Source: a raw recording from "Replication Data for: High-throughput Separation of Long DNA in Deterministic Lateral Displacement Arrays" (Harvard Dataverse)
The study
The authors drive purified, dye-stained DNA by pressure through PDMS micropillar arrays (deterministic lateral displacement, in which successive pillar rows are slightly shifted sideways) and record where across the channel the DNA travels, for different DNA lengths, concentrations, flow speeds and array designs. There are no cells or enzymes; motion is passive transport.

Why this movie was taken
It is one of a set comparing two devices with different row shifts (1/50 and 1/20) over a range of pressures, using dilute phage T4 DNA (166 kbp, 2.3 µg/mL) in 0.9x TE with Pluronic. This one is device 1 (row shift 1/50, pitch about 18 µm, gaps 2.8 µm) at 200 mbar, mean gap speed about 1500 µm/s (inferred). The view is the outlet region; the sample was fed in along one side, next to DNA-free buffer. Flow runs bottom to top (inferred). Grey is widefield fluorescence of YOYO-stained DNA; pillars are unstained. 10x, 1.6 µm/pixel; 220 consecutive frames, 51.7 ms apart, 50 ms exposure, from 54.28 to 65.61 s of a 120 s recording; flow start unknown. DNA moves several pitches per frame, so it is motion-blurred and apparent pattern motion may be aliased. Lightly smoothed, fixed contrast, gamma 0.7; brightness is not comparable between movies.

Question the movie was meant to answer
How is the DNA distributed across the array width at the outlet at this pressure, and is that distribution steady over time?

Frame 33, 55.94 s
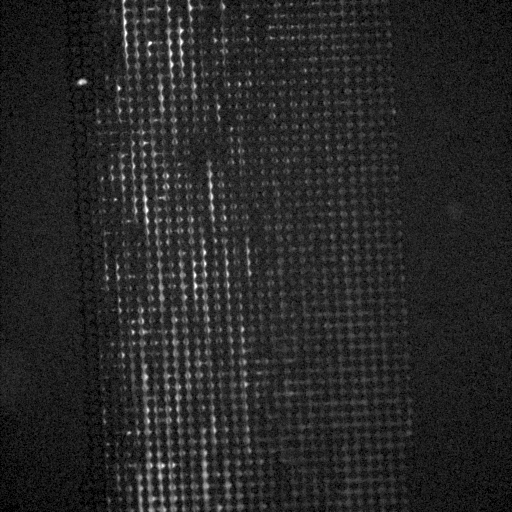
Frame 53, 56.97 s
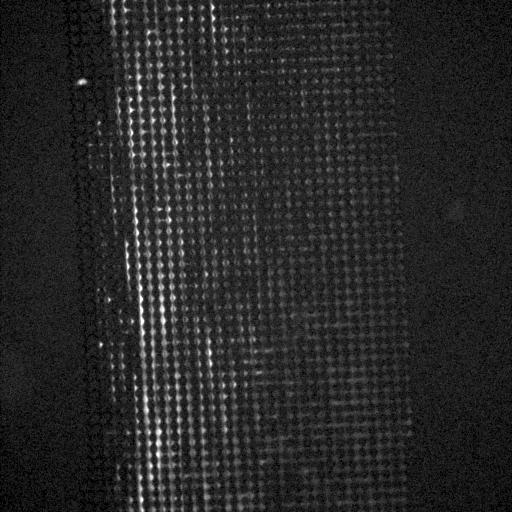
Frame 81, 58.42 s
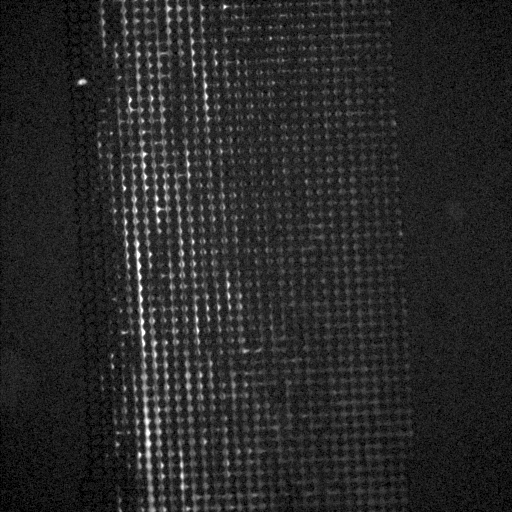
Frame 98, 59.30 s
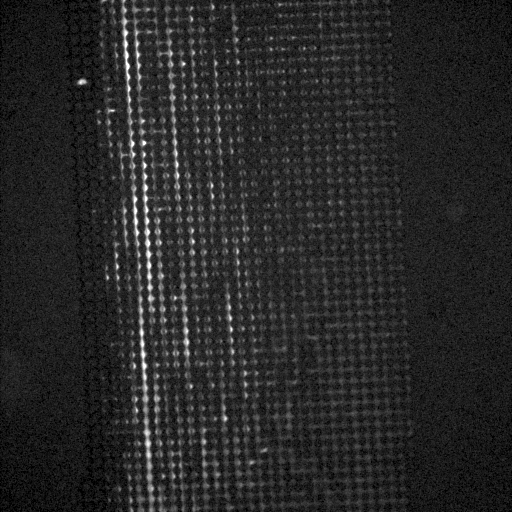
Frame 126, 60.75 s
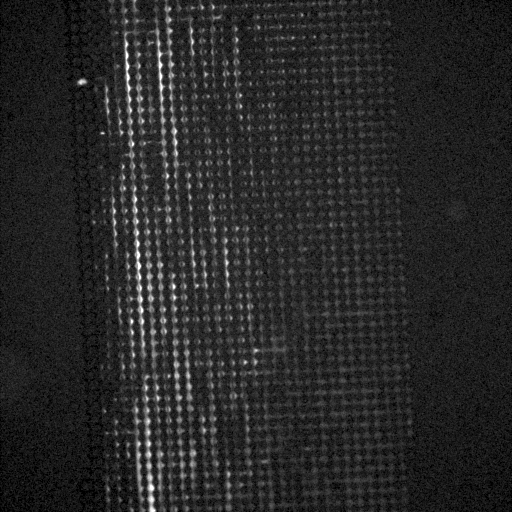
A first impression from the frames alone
DNA lights up the same two interior sideways links throughout the movie. By eye, a short sideways link returns at practically the same row and column at 54.59, 54.90, 56.19, 56.87, 57.49, 58.42, 59.09, 59.76, 60.38, 61.37, 62.04, 62.35, 62.51, 62.66, 63.18, 64.63, 64.94 and 65.25 s. A second returns at 54.28, 58.42, 58.47, 60.07, 61.68, 62.04, 62.51, 63.95, 64.11, 65.14 s. The notes emphasise the right-margin sites and do not show that one interior site lasts 11 s, about 15 passages. Random crossing should scatter over rows. A fixed pillar defect, a stuck tether that stretches and relights, or a local crossflow fits better. If DNA crosses there, a few pillars could set its exit column.

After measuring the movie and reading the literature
Fixed leaky gaps in a DNA-sorting pillar array
In a chip that sorts long DNA with rows of tiny pillars, the same few sideways gaps light up with DNA again and again at both pressures that could be compared, so the places belong to the device, although what is different about those pillars was not seen.

First, what could not be tested: the pillars themselves. There is no brightfield, SEM or flow tracer, so the cause is inferred. The other missing result is an effect on where DNA exits; my test found none but could not have seen a leak of several percent.

What is seen is a fixed pattern. The array should let long DNA follow lanes with only slow seepage through the sideways gaps. The reader's two gaps, at (162, 209) and (170, 165), are real. Adjusted for lane load, they rank 1st and 8th of 845 by variance and exceed same-column controls in about 20% of frames, in 23 and 24 runs. They are two of 14 strongly active gaps. In a separate 100 mbar recording of the same pillars, 13 of those 14 are still raised and 10 strongly so, and the interior map correlates at 0.82 against a shifted null of 0.12. One movie of one was testable.

At 200 mbar the signal crosses left to right: both sites have confidence intervals clear of zero, and 13 of 14 hot gaps and 56 of 72 active gaps agree, against 207 of 434 inactive ones. At 100 mbar the sign is the same at both sites but neither interval excludes zero, and 13 of 18 is not significant. Creep speeds of roughly 90 to 140 and 50 to 65 µm/s are hand-derived from sub-frame lags without errors. The lattice tilt makes rightward the zigzag direction.

Between events the gaps darken to baseline, against a permanent tether. I favour a local crossflow caused by a pillar irregularity or a deposit. Against it, pillar spacing is ordinary and does not predict brightness, and links do not follow their neighbouring lanes. The hot gaps are not dominant: 14 of 447 interior gaps hold 20 to 29% of link signal. Site 1 was weak in the first half of the 100 mbar movie, and ranks depend on normalisation.

Could processing create it? No averaging or projection lies behind the movie: frames are consecutive, and the sites show in single frames. Smoothing is half a pixel, and gamma was undone before measuring. The 50 ms exposure blurs lanes and could distort speeds, but not pick particular gaps. The excerpt is 11 s of 120 s, so longer persistence is unknown.

The source passages read do not report it. Nearest is PMC10893274, where disordered pillar arrangement fixes stagnant zones. What is left as new is modest: the same gaps recurring across two pressures in an array meant to be uniform.

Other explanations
Shared streamlines or lane pattern in both movies, feeding certain gaps without any faulty pillar: about 15%. For: the lane pattern also persists between movies. Against: load normalisation, column detrending, and dark neighbouring gaps in the same column.
Stuck DNA tether that stretches and relights: about 10%. For: fixed place; a bright blob at the left mouth of site 1. Against: the gap baseline falls to zero, and signal crosses left to right at 200 mbar. At 100 mbar the crossing is not statistically secure, so a tether is less well excluded there.
DNA-driven elastic instability or dead-zone washing as cause of the location: about 5%. Against: dilute sample, same places at both pressures. It could modulate timing.
Camera, illumination or static autofluorescence: under 3%. Against: high variance, baseline near zero, traces differ between movies.
Random scatter of crossings over gaps: excluded by the map correlation.

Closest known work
Nearest: PMC10893274 (opened, passages). In deliberately disordered pillar arrays, stagnant and fluctuating zones sit at places set by local pillar arrangement. Same: local geometry fixes where DNA behaves differently. Differs: concentrated DNA, designed disorder, no directional passage. Left as new here: the same individual gaps stay active across two pressures in an array meant to be uniform, with dilute DNA.
PMC9611613 (source, opened in passages): DNA blobs between rows and stretches across gaps; no recurrence at particular gaps.
PMC10603618 (opened, passages): vortices and dead-zone accumulation between pillars; collective and viscoelastic.
PMC5430964 (not opened; abstract opening only): hopping and adsorption between attractive posts; different mechanism.

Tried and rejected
Withdrawn from my first draft: that few gaps carry most crossing. The 14 brightest of 447 interior gaps carry 20% and 29%.
Exit-column claim: step in right lane minus step in left lane across the site is +5.9% and -8.2% at 200 mbar against a null SD of 12.8%, with link brightness versus transfer rho 0.09, p 0.06. At 100 mbar the null SD is 187%, uninformative. A leak of several percent would be missed, so this is undetected, not disproved.
Pillar spacing as predictor: none. Link brightness against neighbouring lanes: -0.12 to 0.06 at lag 0, -0.20 to 0.21 at one-frame lags, 200 mbar.
Not every hot gap moves rightward: 1 of 14 at 200 mbar and 2 of 14 at 100 mbar are negative, e.g. (8,1) at -0.15 and (14,7) at -0.18 by list order.
Wall-edge slope fit failed and was dropped. Literature searches gave no direct match; they cover open PMC titles and abstracts only.

